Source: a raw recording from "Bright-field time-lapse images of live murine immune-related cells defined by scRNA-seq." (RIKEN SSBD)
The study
The depositors filmed single live mouse cells, then isolated each with an automated cell picker and profiled it by single-cell RNA sequencing, which gave its type. One set covers three cell lines (T cell, leukemia, hematopoietic progenitor); another covers primary CD4+ T, CD8+ T and B cells from blood.

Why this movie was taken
It is one of many recordings pairing a cell's appearance over time with its sequenced type; it was not chosen for any event. This cell was typed as hematopoietic progenitor line; the lines were imaged as a mixture (inferred from the file name). Greyscale bright field, 20x, one focal plane, no reporter: brightness is optical contrast and depends on focus. 30 frames, 1 min apart, 0 to 29 min. The field is 32 x 32 µm, enlarged 4x to 0.08 µm per pixel, with fixed contrast and no averaging. The crop appears re-centred on the cell in each frame (inferred), so travel cannot be measured. No treatment, stimulus or control is recorded; medium, temperature and substrate are unknown.

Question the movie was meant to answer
None is stated for this cell; what do its outline, shape, orientation and internal texture look like over 29 min, and do they change?

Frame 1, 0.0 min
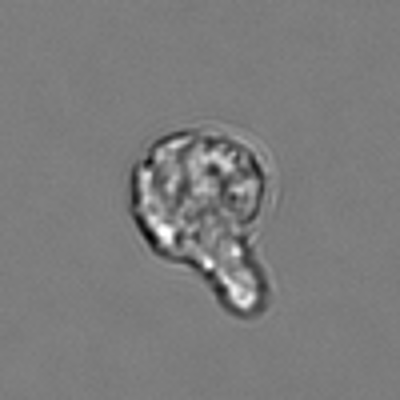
This single mouse cell, typed by its transcripts as a hematopoietic progenitor line, is a blood-forming precursor kept dividing in culture. In such cells a large nucleus usually fills much of the body, and a thin layer of cytoplasm holds the mitochondria and vesicles. Beneath the membrane, an actin-myosin cortex sets the shape: even tension rounds the cell up, while local contraction or actin growth pushes out a bleb, a lamellipodium or a rear tail (uropod). The recording asks how shape and texture vary over half an hour in a cell of known identity, with no stimulus recorded.

The cell starts out polarized. A rounded body about 10 µm across extends one blunt, finger-like process, about 4 µm wide and 5–6 µm long, through a slightly narrowed neck. Refractile granules lie in the process and along one flank of the body, so the process contains organelles or dense cytoplasm, unlike a freshly expanded bleb, which is typically clear. That fits a uropod, as in other migrating leukocytes, but a pseudopod or a long-lived bleb is also possible, and without travel data front and rear cannot be told apart. The continuous outline suggests an intact cell. The mottled body shows no clear nuclear border, so the nucleus cannot be placed.

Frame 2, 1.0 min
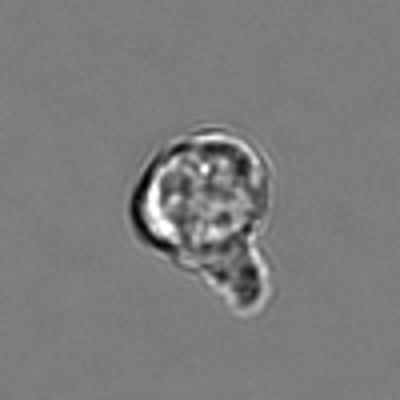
The cell keeps its polarity over this minute: the process stays on the same side, with about the same reach and width, so its cortex neither pulls it back nor extends it measurably. In other cells a simple bleb usually swells and retracts within a minute or two, so persistence slightly favours a more stable, cytoskeleton-supported protrusion, though one interval cannot settle it.

The process and the far side of the body have reversed contrast, from dark-edged to light-edged, while the flank beside the process keeps its dark edge. Uniform refocusing is therefore an incomplete explanation; the cell has probably tilted or lifted part of itself relative to the focal plane. Distinct dark spots now replace the bright granules in the process, which still suggests organelles inside, but their earlier brightness cannot be read as an amount of material. A curved border now separates the body from the process base; it could be the nuclear edge or simply the rounded body in a different focus.

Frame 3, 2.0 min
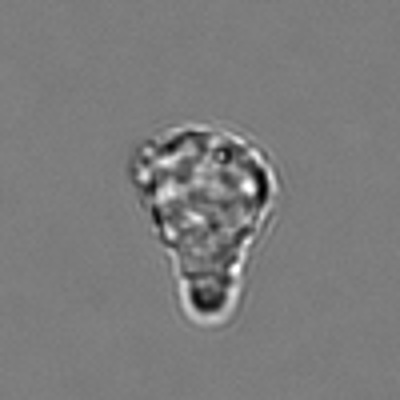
The cell is remodelling its whole outline: within a minute the round body has become a flask tapering into the process. The narrowed neck is gone, the flank beside it has drawn in, and mottled cytoplasm now reaches far down the taper while overall length stays near 16 µm. This suggests cortical contraction, with contents shifting toward the process, although a roll of the cell could contribute: the process has swung by roughly 30° and the flank's thick dark edge has vanished.

A thin line now crosses the process, separating granular cytoplasm from a smoother tip without distinct granules. This could be an organelle-poor, actin-rich pseudopod, or a bleb cap beyond its old cortex, so the earlier lean toward a granule-filled uropod looks weaker. A new lumpy knob, about 2 by 4 µm, has appeared on the body away from the process. It may be a small bleb cluster or a retracting rear, but the direction of movement remains unknown.

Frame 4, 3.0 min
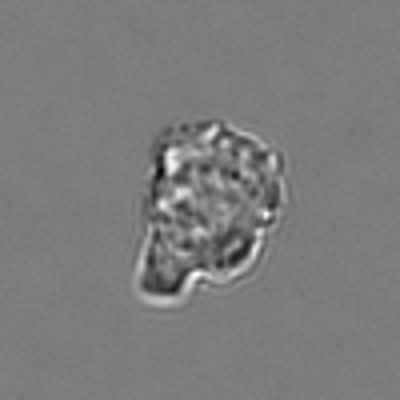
The cell breaks its flask symmetry as the flank beside the process fills out into a broad, rounded lobe, separated from the process by a sharp notch. The process now leaves the body off-centre, about 25–30° from its previous direction, with a blunter, squarer end. Local actin-driven spreading, or pressure pushing out a weakened patch of cortex, could make the lobe while the notch stays under tension. A roll of the cell could also bring this flank into view, and at one-minute sampling the old process may have withdrawn as a new one formed beside it.

The line across the process is gone, and mottled cytoplasm now grades into its darker, smoother end. Loss of an old cortex after blebbing could explain this, as could a pseudopod filling with cytoplasm; tilt could also hide the line. The lumpy knob no longer stands out, though small bumps line the opposite flank, so it was short-lived or has turned out of view, which weakens the idea of a stable rear.

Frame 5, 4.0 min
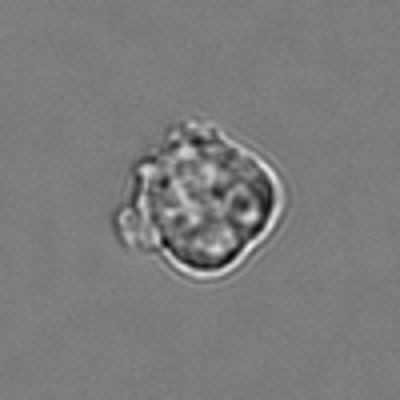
The cell no longer projects a long process and has become compact: overall length falls by about 2 µm, to 13 µm, and two broad, shallow lobes now form a smooth edge where the process and notch were. Cortical contraction may have pulled the process back, or the body may have flowed into it, as amoeboid leukocytes do; re-centring hides which of the two moved. The process may also have tipped toward or away from the viewer, so its disappearance from the outline does not show that it dissolved.

The opposite side is now crumpled, with a small lumpy cluster at one end and a knob of about 3 µm near the former process base. The knob lies about 45° beyond the process's last position, in the direction the process has been swinging since 1 min, so a shortened or tilted process is a good candidate for it. Small blebs or membrane folded during retraction remain possible. Together with the earlier bumps, this side partly revives a smooth-front, lumpy-rear polarity.

A ring about 3 µm across around a dark spot now stands out inside one lobe; it may be a vacuole or a nuclear feature brought into focus.

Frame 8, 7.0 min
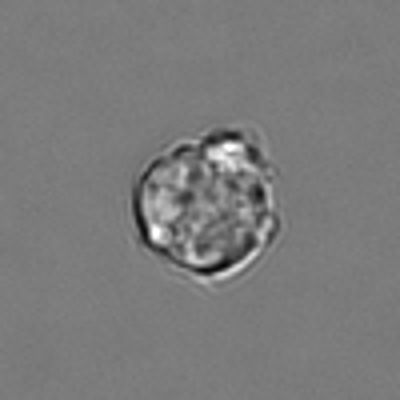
The cell stays compact and keeps reshaping its edge locally, without showing another long process. Within a minute of the last note the crumpled side had mostly smoothed, leaving one blunt, refractile corner. The cell then became broader and angular, with faint, thin-looking margins, before rounding to about 11–12 µm with a refractile bulge roughly 4–5 µm wide and 2 µm high. Cycles of cortical weakening, pressure-driven bulging and actomyosin recovery could do this, as could brief spreading and ruffling. The bulge's brightness shows refraction or focus, not necessarily dense contents.

The irregular edge moves around the cell by roughly a quarter turn, from the corner at 5 min to the bulge at 7 min, in the same direction as the process swung before it. One short or foreshortened tail carried round as the cell rolls would explain this order, and new protrusions arising elsewhere would too. The quick smoothing suits small blebs or slack membrane, but it does not exclude a tail that has tipped out of the focal plane.

The ring did not persist: a single dark spot, then a pair, appeared near the opposite margin. Moving vesicles or changing focus could explain this; the spots cannot be tracked as one structure.

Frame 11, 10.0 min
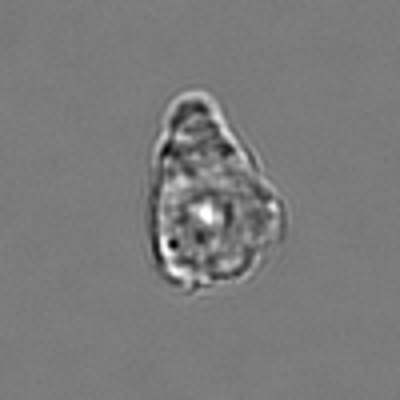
The cell regains a long axis, going from a compact body to a tapered form about 16 µm long, close to its length at 2 min. The refractile bulge seen at 7 min was replaced by a broader cap, then a blunt, granular protrusion, and now a cone about 4 µm wide near its tip. This order suggests one outgrowth, although a roll could have shifted its direction or brought a tipped process back into view. Mottled cytoplasm fills the cone, so pressure-driven flow, actin assembly at the tip, or both may be extending it. Curved bands near the tip could be remnants of old cortex or layered cytoplasm.

At 8 min a lumpy cluster appeared on one flank, and it had smoothed by 9 min, so it probably consisted of short-lived blebs or membrane folds. A new shallow lobe now swells from the opposite flank. In human progenitors from cord blood, single cells switch several times per cell cycle between a round form and a polarised form with a uropod [PMC5531424]. A similar switch within minutes is one reading here; a lasting process that turned out of the plane is the other, and the outline alone cannot separate a pseudopod from a uropod.

A dark spot stays near the flank from 9 to 10 min, plausibly one vesicle or granule.

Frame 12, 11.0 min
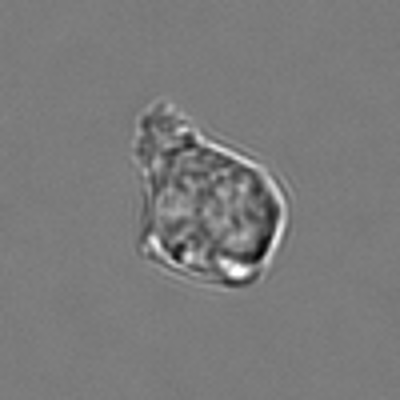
The cell turns its smooth cone into a crumpled, faint-edged knob about 4 µm across, joined to a body that has become broader and rounder, about 11 µm across. Overall length holds near 16 µm, so the end has changed texture and edge more than reach. The flank that carried the shallow lobe is now a long, smooth, taut-looking edge, so the lobe has probably expanded and merged with the body. Actomyosin contraction in the cone could drive some cytoplasm toward a softer cortex there, leaving slack, folded membrane or small blebs at the end. A roll of the cell could contribute, and the projected outline does not show how much volume moved.

Smooth margins opposite a lumpy end recall the shape at 4 min and fit a tail, so the cone need not have been an advancing pseudopod. A refractile cap about 3–4 µm wide, bounded inside by a dark band, sits opposite the knob; it may be a new bleb or a tilted edge. The other flank is slightly concave between the knob and a small corner, as if held under tension or pinned by adhesion.

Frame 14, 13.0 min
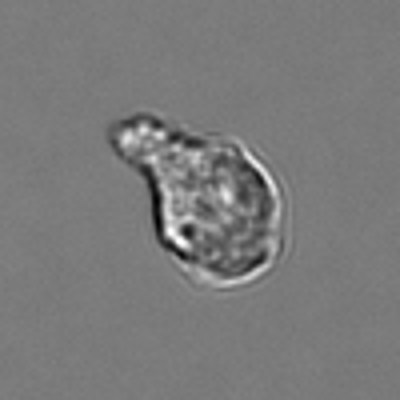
The cell keeps its tail-like knob while the opposite end bulges and settles within about two minutes. By 12 min the knob had rounded to 5–6 µm and a notched, shallow lobe with a smooth, organelle-poor patch had appeared near the former refractile cap, stretching the cell from about 16 to 18 µm. By 13 min the notch is gone and a continuous, rounded margin replaces the lobe. This sequence fits a bleb that pressure pushed out and the body then filled or a rebuilt cortex drew in, though brief actin-driven spreading or a roll could look similar.

The knob has narrowed to about 4 µm, over a visible neck, and contains refractile granules, so this end still holds, or has regained, organelles. Its persistence since 11 min strengthens a uropod-like reading, with bleb-like activity at the other end, but travel remains unknown. The concave flank suggests continuing tension, and a dark spot beside its corner is plausibly the same vesicle as at 11 min.

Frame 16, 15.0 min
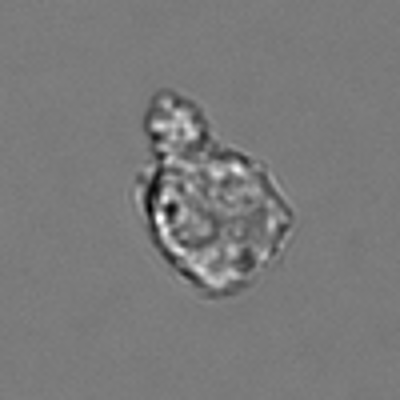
The cell keeps its knob while its body rounds up and then becomes angular again. By 14 min the concave flank has filled out, leaving a nearly round body about 11 µm across. The knob, now about 5 µm wide, is set off by a sharp neck. Evening tension in the body cortex, or release of an attachment along that flank, could round it while a contractile neck keeps the knob separate. The granules still inside the knob fit a uropod-like store of organelles.

A shallow lobe on the opposite shoulder at 14 min has given way to a pointed corner by 15 min, and a faint, thin fringe now lies outside the flank near the neck. Bleb recovery followed by local actin growth or a pinned edge could explain this sequence, as could tilt. The knob and the flank's dark spot have both shifted the same way around the body, by about 30° and 40° since 13 min, so the whole cell probably turned. The knob's four minutes in plain view are the longest continuous sighting of a tail so far, though its role in movement remains unproven.

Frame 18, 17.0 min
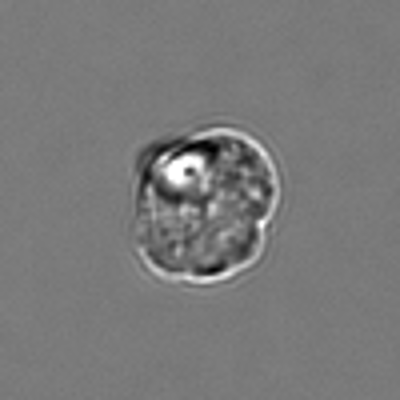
The cell's tail drops out of the outline within one minute, after thinning first. At 16 min it is still fully extended, with overall length unchanged near 17 µm, but it has narrowed to about 3 µm and become faint-edged, while the body has rounded to nearly 11 µm and lost its pointed corner. By 17 min no knob projects, and the body is about 12 µm across, with broad shallow lobes separated by a sharp notch.

A strongly refractile dome, 4–5 µm wide with a dark central spot, now lies just inside the margin where the tail was attached. Its place and its size, close to that of the knob at 15 min, make a tail folded over or under the body and acting as a lens the likeliest reading. Weak attachment could let the cell roll far enough in a minute to do this. A vacuole is possible, and so is real retraction, with actomyosin squeezing the tail's contents into the body and the added pressure raising lobes where the cortex is weaker. The light-edged margin suggests a changed height or focus. The tail's lifetime therefore cannot be read from its disappearance.

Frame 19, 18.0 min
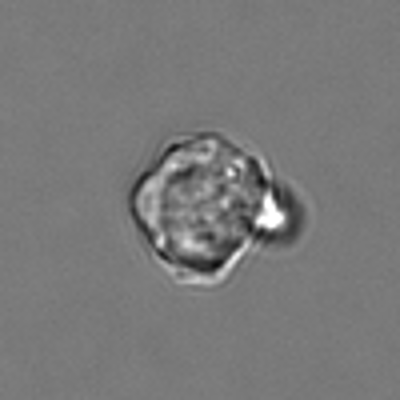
The cell turns a compact, smoothly lobed body into a faceted one with a knob, now at the site of the earlier notch. The knob is strongly refractile, about 5 µm wide, extends roughly 3 µm beyond the margin and is blurred, so it probably lies above or below the focal plane. The dome has vanished from its place about a third of the way round the body. A roll could have carried a folded tail from over or under the body to its edge, which would fit the similar size and brightness of dome and knob. A fresh bulge at the notch, with separate loss of the dome, is the alternative, and one frame per minute cannot decide.

Around the mottled core, about 8–9 µm across, shallow, smoother caps 1–2 µm deep now line two sides, with small corners between them. These fit low blebs bounded by tense or attached cortex, though thin spread margins could look alike. The core could be the nucleus or granular cytoplasm; its border is too uneven to decide.

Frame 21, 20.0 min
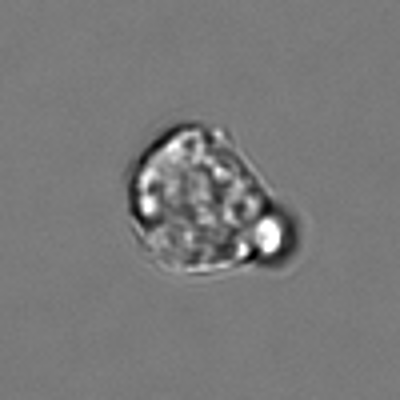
The cell keeps its knob and moves it out and back in, while the caps and facets of the rest of the margin are replaced. By 19 min the body tapers into the knob through a short neck of granular cytoplasm, and the whole cell is about 15 µm long. This supports a part of the cell rather than a stuck particle. By 20 min the neck has shortened and the knob, still about 5 µm across, sits against the body about 20° further round. Contraction at its base probably drew it in, though tilt could foreshorten the neck. It has now been at the margin for two minutes, which only slightly favours a tail-like structure, because a bleb can itself take 1–2 min to retract [PMC4632591]; its granular neck is the better evidence.

The low caps of 18 min have gone, probably filled or drawn in. One flank is now straight for about 7 µm between a small corner and the knob, with a thin fringe outside, consistent with tension between anchored points.

A rounded region 6–7 µm across at 19 min may be the nucleus, but granules obscure its border by 20 min.

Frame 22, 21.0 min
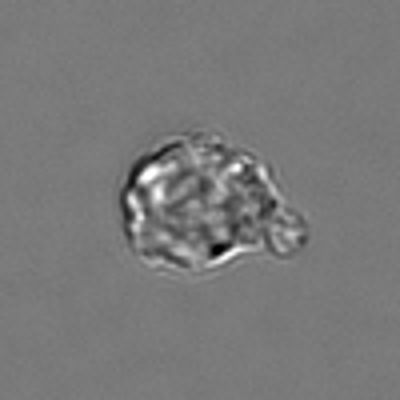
The cell keeps its knob while the body beside it relaxes and the opposite side tightens. The straight flank has filled out into a rounded shoulder, leaving only a short straight stretch near the neck, and its corner has given way to small bumps. The other flank has become concave where it meets the knob. Release of an attachment or local weakening of the cortex, with contraction across the neck, could redistribute tension this way; a slight roll could too.

The knob has changed from a blurred, refractile dome to a sharply outlined body about 3.5–4 µm across with internal texture, so it has probably moved into the focal plane. Its earlier 5 µm width was probably inflated by defocus, and shrinkage cannot be inferred. The texture could be organelles or folded membrane, and it argues against a clear, newly expanded bleb. Three minutes after appearing at the margin, the knob still fits a tail-like structure.

A dark spot lies inside the concave flank, but it may be a vesicle or edge refraction.

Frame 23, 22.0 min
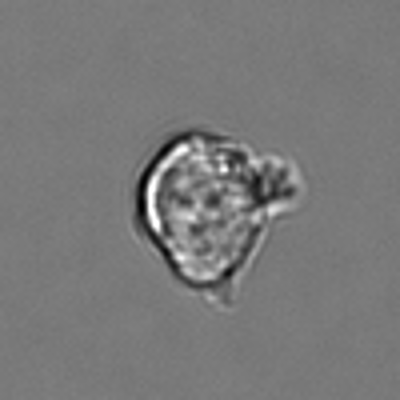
The cell rounds out and smooths its body while the knob crumples. The bumpy margin opposite the knob has become one long, smooth, taut-looking arc, and the concave flank has filled into a blunt end, leaving a pear-shaped body about 10 by 12 µm. Pressure pushing cytoplasm into a softened flank, followed by cortical tightening, could do this within a minute. The knob is still about 4 µm wide but has lost its round outline and become a ragged fan with dark streaks meeting at its base, as if membrane were gathered by contraction at the neck. That favours folded, tail-like membrane over a pressurised bleb, although it could also be ruffling.

The knob has swung back by about 35°, reversing the turn it made between 19 and 20 min, so if the whole cell is turning it is not turning steadily one way. A faint, pointed tag about 2 µm long has appeared at the blunt end, with a thin fringe running toward the knob. These could be membrane pinned as the body moved, or a thin new protrusion. The large dark spot inside the former concave flank has gone with the concavity, so edge refraction now looks likelier than a vesicle.

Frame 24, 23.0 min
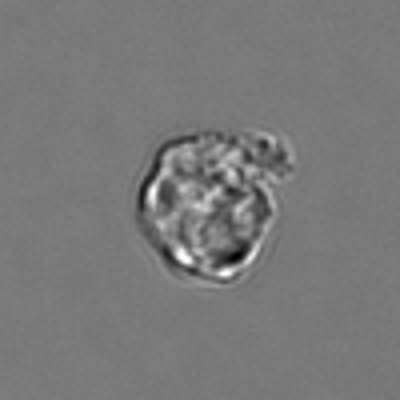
The cell loses the single taut arc across its body while the knob loses its tight neck. The smooth margin is now shallowly scalloped, and the pear shape has become a faceted body about 11 by 12 µm, with no gain in projected area. This fits cortical tension breaking into patches, with cytoplasm pushing out the flank below the knob into a shoulder with a small corner.

The knob is still about 4 µm wide and projects as far as before, but its streaks no longer converge at a tight base. Separate dark spots replace them, and granular cytoplasm appears to run into it through a broader junction. The neck has probably relaxed, or the body now overlaps it, which weakens my last reading of membrane gathered by a contracting neck. The knob also sits roughly 20–25° further round, in the same direction as its last swing, so a turn could contribute.

The pointed tag and fringe are gone, so they were short-lived or have left focus. A dark patch about 2.5 µm long lies inside a light rim near the tag's former site; it could be the tag folded under, a low bleb's base, or edge refraction.

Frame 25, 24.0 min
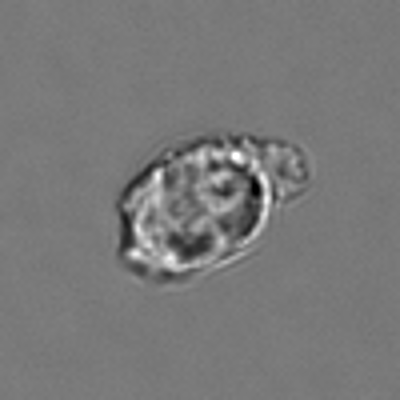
The cell elongates along the knob's axis and shows the knob clearly set apart. In one minute the faceted body has become an oval about 9 by 13 µm, or roughly 17 µm long with the knob, which has swung back by about 15°. Actomyosin tension along the flanks could narrow the body and push cytoplasm toward both ends, although a roll could also present a longer profile.

A smooth, continuous body edge now bulges beside the knob, where granular cytoplasm seemed to run into it at 23 min. The neck may have tightened again, or the body may simply overlap the junction. The knob is still about 4 µm wide but paler, with a loop-like internal outline, so its remaining contents cannot be judged.

The far end has formed a concave edge about 3–4 µm long between two corners, consistent with cortex pinned at both points or a gap between low blebs. A thin fringe has reappeared along one flank. A 3-µm ring around a dark spot recalls the one at 4 min, but its identity is unresolved.

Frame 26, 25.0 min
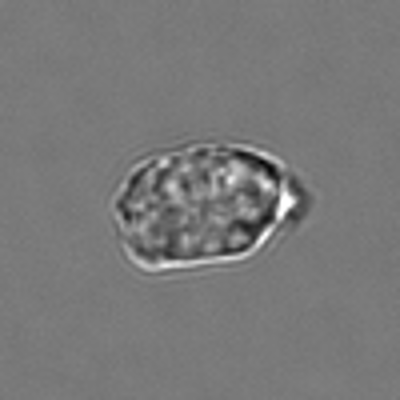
The cell pulls its margin into a smooth, faceted outline and draws its knob into a short, pointed end. The body remains elongated, about 10 by 13–14 µm. The concave far end has filled out, and the flank below the knob is nearly straight for 6–7 µm before angling toward it. Actomyosin tension evening out along the cortex could do this, with straight stretches held between stiffer or attached points. The quick loss of the concavity favours a gap between low blebs, or a released attachment, over lasting pinning.

The textured knob is now a dark cap projecting about 2–2.5 µm beyond a highly refractile wedge. Contraction at its base may have shortened it, but tilt could also foreshorten it. The knob and long axis have turned together by about 20°, favouring rotation of the whole cell over a knob sliding around the body.

The 3-µm ring has gone, and finer granules fill the body without a clear nuclear border. Since the rim contrast also changed, a shift in focal level is likelier than organelles rearranging.

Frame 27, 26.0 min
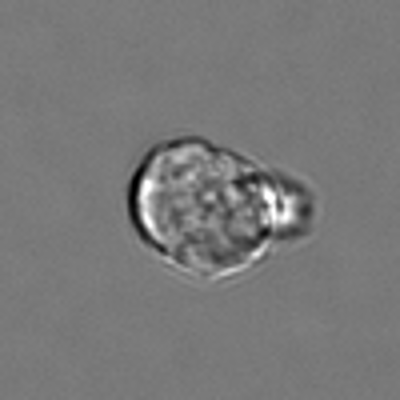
The cell rounds its body and pushes its knob out again. In one minute the oval shortens from about 13–14 to 11–12 µm and widens from 10 to about 11–12 µm, so its projected area barely changes. Tension spreading more evenly through the actomyosin cortex, or release of attachments at the far end, could round it this way, with some cytoplasm possibly squeezed into the knob.

The pointed cap is now a blunt stub about 5 µm wide, projecting roughly 3.5 µm, with refractile material continuing across its base. My last note's shortening was therefore brief, or mostly foreshortening by tilt. The knob points almost the same way as before and has probably persisted since 18 min, which strengthens the tail-like reading.

The far end has become dark-edged while the flank below the knob stays light-edged, so tilt probably contributes to the apparent rounding. The straight flank now meets at a low corner, and a small step on the opposite flank leads into a taut-looking slope toward the knob, suggesting tension is still uneven there.

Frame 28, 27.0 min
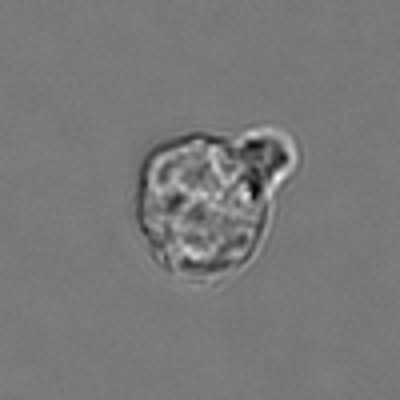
The cell swings its knob about 35° around the body and separates it again behind a sharp notch. The blurred, refractile stub is now a rounded, light-rimmed lobe about 4 µm wide, projecting roughly 3 µm, with dark, textured contents. Contraction at its base could have rounded it, while its sharper outline suggests it also moved closer to the focal plane. The earlier bright wedge was therefore probably mostly refraction.

The taut slope beside the knob has gone, so tension there was released or the knob moved into it. No body landmark clearly turns with the knob, so pivoting at a flexible neck is as plausible as whole-cell rotation. A new bulge at the former step, with loss of the old stub, is also possible and makes continuity since 18 min less secure.

The body stays compact, about 10.5 by 11–11.5 µm. Opposite the knob, its margin has become uneven, with a faint outer fringe that could be slack membrane, low blebs or thin spreading.

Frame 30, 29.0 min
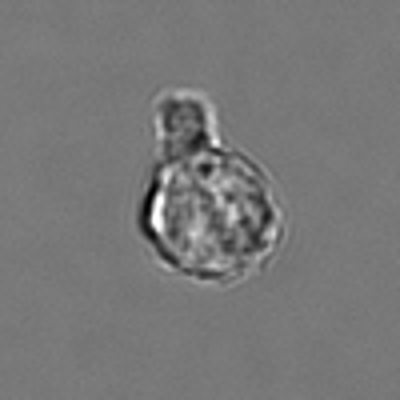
The cell extends its knob into a blunt process while the body stays rounded. By 28 min the projection has lengthened from about 3 to 5–6 µm at roughly 4 µm wide, then holds near 5 µm. Cytoplasm pressed into it by body contraction, or actin assembly along it, could do this; less foreshortening after tilt could also contribute. Its dark, granular contents and persistence argue against a clear, fresh bleb.

The process swings about 30°, then another 40°, in the same direction. From 28 to 29 min the thick dark margin shifts by a similar angle, and a dark spot near the process base moves the same way, though further. Whole-cell turning now looks likelier than the pivoting I considered at 27 min, but rim shading also depends on tilt and the spot may have moved within the cell. The stepwise swing also makes a replacement bulge less likely. A lobe swells beside the neck at 28 min and settles into a low, uneven corner by 29 min, like a recovering bleb.

The cell ends with a round body and one process, as it began. Whether it rebuilt this process after the intervals without one, or only turned it out of view, cannot be decided, and whether it marks the rear remains unproven.

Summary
This blood-forming progenitor behaves as a soft body with one tail-like process; its outline probably reflects a balance between actomyosin tension, internal pressure and local actin growth, none of which was imaged directly. It starts with a 10-µm round body and one granular process (0–1 min), becomes a flask (2 min), and is compact by 4 min. From 1 to 7 min the most prominent irregular edge, first the process, then a knob, a corner and a bulge, moves steadily round the body in one direction, so the process may have been shortened or tipped out of focus rather than lost. A cone appears by 10 min and becomes a knob by 11 min, which stays in view to 16 min. At 17 min the tail no longer projects, but a refractile dome of similar size lies where it was attached, probably the tail folded over or under the body. A knob returns at 18 min and is visible at every later time, probably as one structure. It shortens, crumples and extends while the body alternates between round, faceted and oval, and at 29 min it is a blunt process about 5 µm long. Shallow lobes come and go within a minute or two, as blebs do. The outline remains continuous, which suggests an intact cell.

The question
The movie answers partly. The outline clearly changes: a round body with a process (0 min), compact (7 min), compact and lobed (17 min), faceted with a crumpled knob (23 min), and round with a process again (29 min). Something projects more than 3 µm beyond the rounded body in 23 of 30 frames; in three other recordings of this line, nothing clearly exceeds 3 µm, so this shape is not typical of every cell. Orientation of the process also changes, from one side of the body to nearly the opposite side, swinging one way early on and both ways later. Internal texture stays mottled throughout, but rings, spots and the dome at 17 min come and go with focus, so organelle rearrangement is not shown. No nucleus can be placed reliably. Rolling, one focal plane and one-minute sampling limit mechanism; re-centring hides front, rear and speed.

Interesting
1. The cell repeatedly shows one granular process about 4 µm wide, the last in view for about 11 min. It could be a single uropod-like tail that turns out of view, or a polarity that is lost and rebuilt, as human progenitors switch between round and uropod-bearing forms several times per cell cycle [PMC5531424]. Recurrence is fairly certain; continuity and identity are not. Uncropped tracks, z-stacks and labels for ezrin/moesin, CD44 and the centrosome would test this.

2. Shallow, smooth caps appear away from the knob at 12 and 18 min, and a lobe swells beside the neck at 28 min. They could be blebs relieving pressure as the tail contracts; blebs elsewhere grow in 10–30 s and retract over 1–2 min [PMC4632591], so one frame per minute barely samples them. Confidence is low to moderate. Membrane and F-actin imaging every few seconds, with and without a ROCK or myosin II inhibitor, would separate blebs from actin-driven spreading.

3. The process swings about 70° at 27–29 min, while a dark spot near its base and the thick margin shift the same way at 28–29 min; a spot and the knob also shift together at 13–15 min. Weak attachment could let the whole cell turn. Confidence is moderate. Labelled nuclei or surface beads, on adhesive versus passivated substrates, would distinguish turning from a moving protrusion.

